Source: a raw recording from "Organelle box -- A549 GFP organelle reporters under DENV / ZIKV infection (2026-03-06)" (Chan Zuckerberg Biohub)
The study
Live A549 human lung adenocarcinoma cells, each well carrying one GFP-tagged organelle marker (six in the set), were imaged in 3D every 6 hours on a spinning-disk confocal, with Dengue virus, with Zika virus, or uninfected (two replicate wells).

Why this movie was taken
It is one of 8 Zika fields (well D6) for the PEX3 marker, in a collection made to follow organelles and cell state under infection; 9 Dengue fields (C6) and 17 uninfected fields (A6, B6) share its layout and contrast. Left: GFP-tagged PEX3, marking peroxisomes, as a maximum projection that may not span the cells' whole depth (gamma 0.7; brightest parts can saturate). Right: label-free phase of the same field, one plane, reconstructed from brightfield. 0.353 µm per pixel. Four frames, at 0, 6, 12 and 18 h after the first; filming began a few hours after virus was added, exact time and dose not given. No channel shows which cells are infected. Cells can move, divide or detach unseen between frames. Bleaching, drift and focus are uncorrected. Fields of one well may overlap and are not independent replicates. The field was not chosen for what it shows and may be uneventful.

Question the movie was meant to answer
Do the amount, brightness or distribution of the peroxisome marker, or the number and appearance of the cells, change over 18 h in a Zika-exposed well, and if so when and in which cells?

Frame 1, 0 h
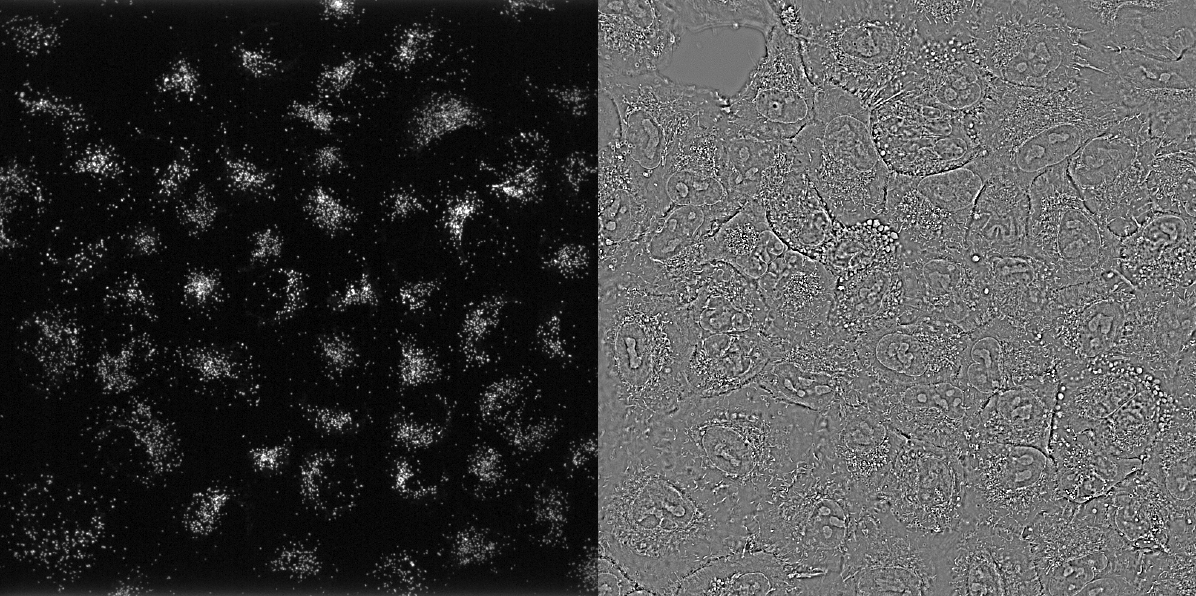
These A549 cells form a nearly confluent epithelial sheet whose peroxisomes carry GFP-PEX3. PEX3 is a peroxisomal membrane protein that docks PEX19, the chaperone delivering other membrane proteins, so it is needed to build and maintain these organelles. Peroxisomes shorten very-long-chain fatty acids, start ether-lipid synthesis, handle hydrogen peroxide and host MAVS, an adaptor for antiviral signalling. Zika replicates on remodelled ER membrane, and in other studies flavivirus capsid proteins bound PEX19 and infected cells lost peroxisomes. The experiment asks whether such a loss, or any redistribution, develops here.

For now the peroxisome population looks intact. Nearly every cell holds many separate puncta over a dark cytosol, as expected if the tagged PEX3 sits in peroxisomal membranes. Most crowd beside the nucleus, some in crescents around it, probably gathered along microtubules near the centrosome; broad, flat cells scatter theirs more widely. Brightness and density already vary between neighbours, so a single dim cell cannot be read as infected.

In phase, the cells are spread, with clear nuclei and nucleoli and one cell-free gap. A few carry crowded round vesicles or droplets of unknown identity, but widespread rounding is absent. Virus was added hours ago, so this is an early state rather than a true pre-infection baseline.

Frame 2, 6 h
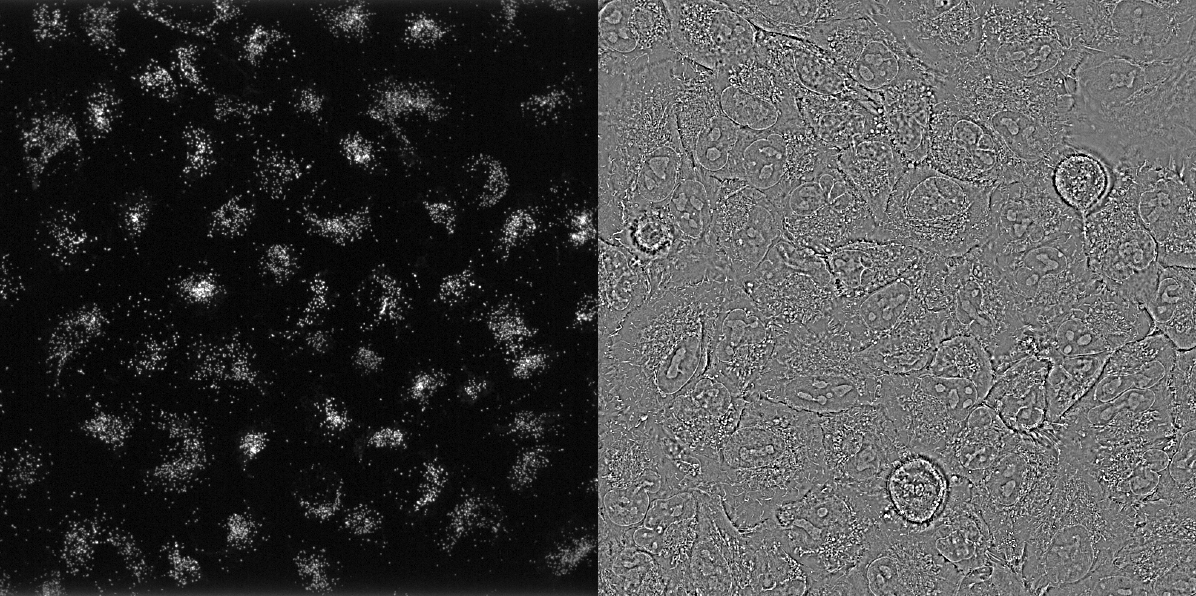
The peroxisome population holds through this interval. Nearly all cells still keep GFP-PEX3 in separate puncta over a dark cytosol, crowded beside nuclei or scattered through flatter cells, with a similar range between cells; total signal is unchanged and the number of resolvable puncta is within about 5%. Membrane-bound PEX3 is therefore not visibly being lost, either because infection is too early or sparse or because Zika spares these organelles at this stage. One cell carries a bright rod among its puncta, as one did at 0 h, perhaps an elongated or clustered peroxisome, so this is not new.

The sheet itself is active. The former gap is no longer seen, probably filled by migrating cells, although a field shift could contribute. Three cells have rounded up. The two larger ones, about 23 µm across, have smooth outlines and no clear nucleus, which fits mitosis, but no chromosome plate can be made out. Their peroxisomes form one-sided crescents, with some 85 to nearly 100% of the signal in one half of the cell. Dividing HEK293 and HeLa cells instead gathered peroxisomes at both spindle poles [PMC2633614], so the crescents do not by themselves support division; a projected spindle seen obliquely, or a cell rounding for another reason, could give them. Early death remains possible for both, and especially for the smaller, rougher cell. The large bright droplets are less evident, though focus could account for that.

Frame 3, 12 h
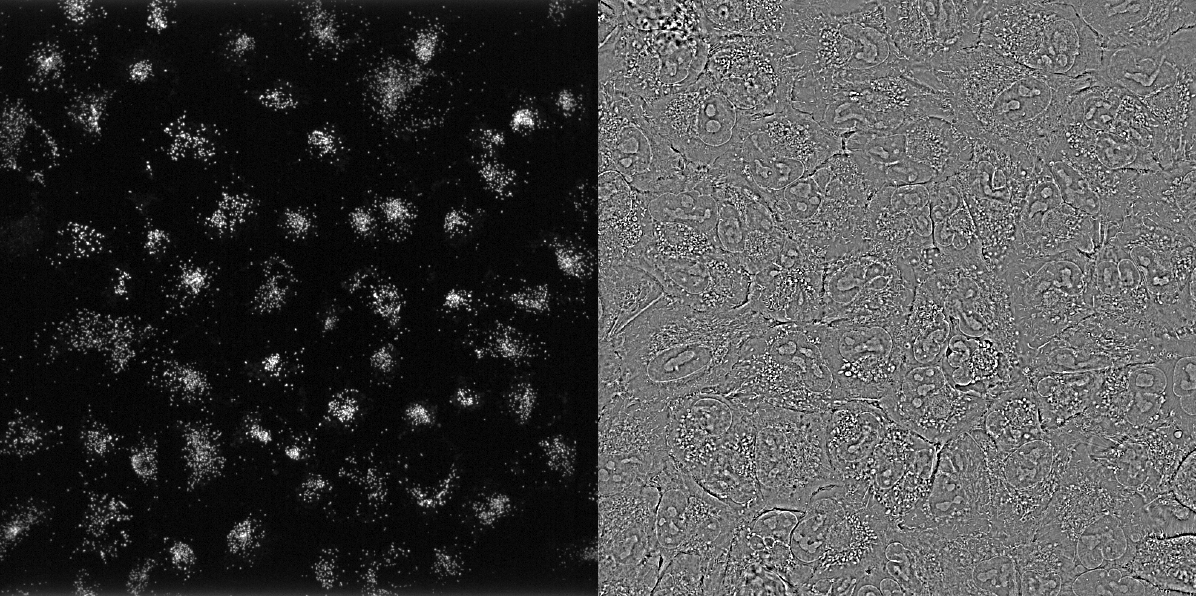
The cells keep their peroxisomes but pack many of them closer to the nucleus. The typical spread of puncta in a cell has fallen from about 6.6 µm at 0 h to 5.7 µm, with more compact, rounded clusters and fewer broad sprays or crescents. Total GFP-PEX3 is nearly unchanged, while resolvable puncta are about 16% fewer than at 0 h; crowding makes neighbours merge in the image and could explain most of that. Dynein-driven transport along microtubules or narrowing of cells as the sheet crowds could produce the packing, and uninfected fields that filled in also tightened their clusters. Perinuclear remodelling by Zika is a third possibility. Some flat cells still scatter their peroxisomes, and one vesicle-packed cell at the edge shows only faint, diffuse GFP with few puncta, which could be loss or simply low expression.

Many cells are now packed with round vesicles or droplets where fine threads and grains were common before. In several, the peroxisome cluster lies inside the vesicle patch, so both occupy the same juxtanuclear zone. The bodies could be lipid droplets, swollen endosomes, rounded mitochondria or ER-derived vacuoles, and infection is only one possible cause, because a few cells had large droplets at 0 h and focus affects them.

One cell in mid-sheet has pulled away from its neighbours, leaving dark clefts, with its lobed nucleus pushed aside by a ball of vesicles that has peroxisomes at its core; it is probably in distress. The two large rounded cells are gone, consistent with completed division, though detachment is not excluded. A rough, granular clump at one edge may be a dying cell, but most of the sheet remains attached.

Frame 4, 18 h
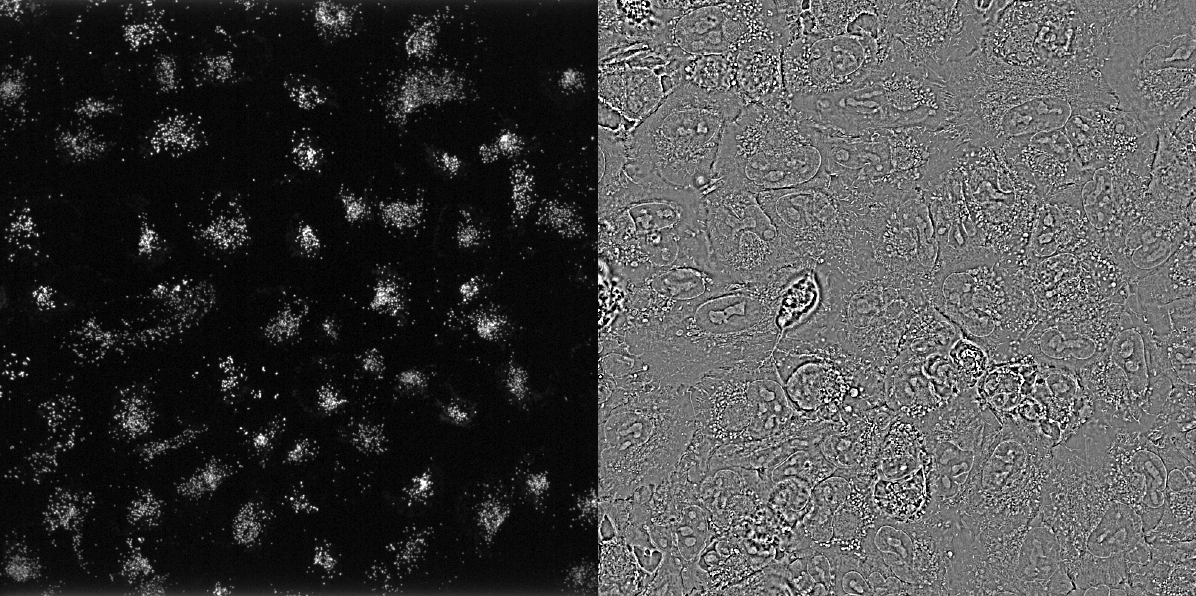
Damage is now visible in several small groups of cells, while peroxisomes persist across the sheet. One cell has pulled into a dense, refractile spindle with a thin tail. Near it a cluster of neighbouring cells has rounded or filled with large vacuole-like compartments, a touching pair is crammed with vesicles, and granular clumps lie at the edges. Strongly textured cells cover about 7% of the field, against 1 to 2% earlier. Other Zika fields of this well also gain such cells by 18 h, whereas three uninfected fields stay at or below about 0.2% at that time. Retraction and vacuolation fit early virus-induced damage: A549 cells began rounding about 24 h after Zika infection [PMC9431523], and Zika can swell the ER into vacuoles before death [PMC6971992]. Crowding remains an alternative, because the uninfected fields began sparser and the Zika fields share one well.

Nearly all cells still keep GFP-PEX3 in separate puncta, including the vacuolated ones, so no general peroxisome loss has developed. The packing seen at 12 h has neither progressed nor reversed: typical spread stays near 5.7 µm. Total signal is within about 5% of the first frame, but resolvable puncta are now about a fifth fewer. Merging of crowded puncta explains part of this; a modest fall in number cannot be excluded, and other Zika fields disagree on it. Round vesicles remain abundant, and are if anything more numerous than at 12 h, though focus limits the comparison. A few unusually large, bright bodies lie in and beside one vesicle-filled cell, perhaps fused or clumped peroxisomes or fragments of that cell.

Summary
A549 cells keep PEX3 in peroxisome membranes, where it receives PEX19 and the membrane proteins PEX19 carries. Microtubules and their motors position the organelles in the cell. At 0 h nearly every cell in this almost confluent sheet held separate GFP-PEX3 puncta, mostly beside the nucleus, with wide variation between neighbours. By 6 h the gap was no longer seen, probably filled by migrating cells. Two large rounded cells with one-sided peroxisome crescents were possibly in mitosis, and a smaller, rougher one may have been dying. At 12 h more cells held compact juxtanuclear clusters, many were packed with round vesicles or droplets, and one mid-sheet cell had retracted around a vesicle ball; the large rounded cells were gone. At 18 h the clusters were still compact and vesicles still abundant. One cell had retracted into a refractile spindle, a cluster of neighbours had rounded or carried large vacuoles, and others looked granular. Most of the sheet stayed attached, and its peroxisomes persisted throughout.

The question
The movie answers the question partly. Peroxisomes persist in nearly all cells in all four frames, with no general dispersal of the marker into the cytosol. Total GFP-PEX3 stayed within about 5%. Resolvable puncta fell by about a fifth, partly because packed puncta merge in the image; a modest real loss is possible, and neighbouring Zika fields do not agree on it. Loss in a few infected cells could be hidden by neighbour-to-neighbour variation. Distribution changed between 6 and 12 h, typical spread per cell falling from about 6.4 to 5.7 µm and staying there at 18 h. Uninfected fields that filled in tightened too, so crowding may suffice. Cell appearance changed more: vesicles were prominent from 12 h, and strongly textured, retracted or vacuolated cells rose from 1 to 2% of the field to about 7% at 18 h. Other Zika fields showed the same trend and three uninfected fields did not, which points toward the virus. That is not proof: the uninfected fields began sparser, the Zika fields share one well, and no infection marker is present. Cell number shows no obvious collapse.

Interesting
Large vacuoles appear in adjacent cells at 18 h, close to granular cells. This could be a focus of local viral spread, or shared stress. The vacuole-like compartments are fairly certain, their cause is not. Staining for Zika envelope protein and an ER marker, alongside uninfected wells at equal confluence, would test this.

In several cells at 12 h the peroxisome cluster lies inside the vesicle patch beside the nucleus, including the retracting cell with a displaced nucleus. If the vesicles are lipid droplets, a metabolic shift could draw the two organelles together; if they come from ER, viral remodelling could gather both. Confidence is low, because this zone collects many organelles and across the field the overlap is weak. A lipid dye and an ER marker with GFP-PEX3, imaged in 3D every few minutes, would test it.

In the two large rounded cells at 6 h nearly all peroxisomes lie in one half of the cell. Dividing HEK293 and HeLa cells gathered them at both spindle poles [PMC2633614], so either these cells were not in an ordinary division or their daughters might inherit unequal shares. The one-sidedness is clear in projection, its meaning is a guess. Chromatin labelling and counting peroxisomes in both daughters would test it.

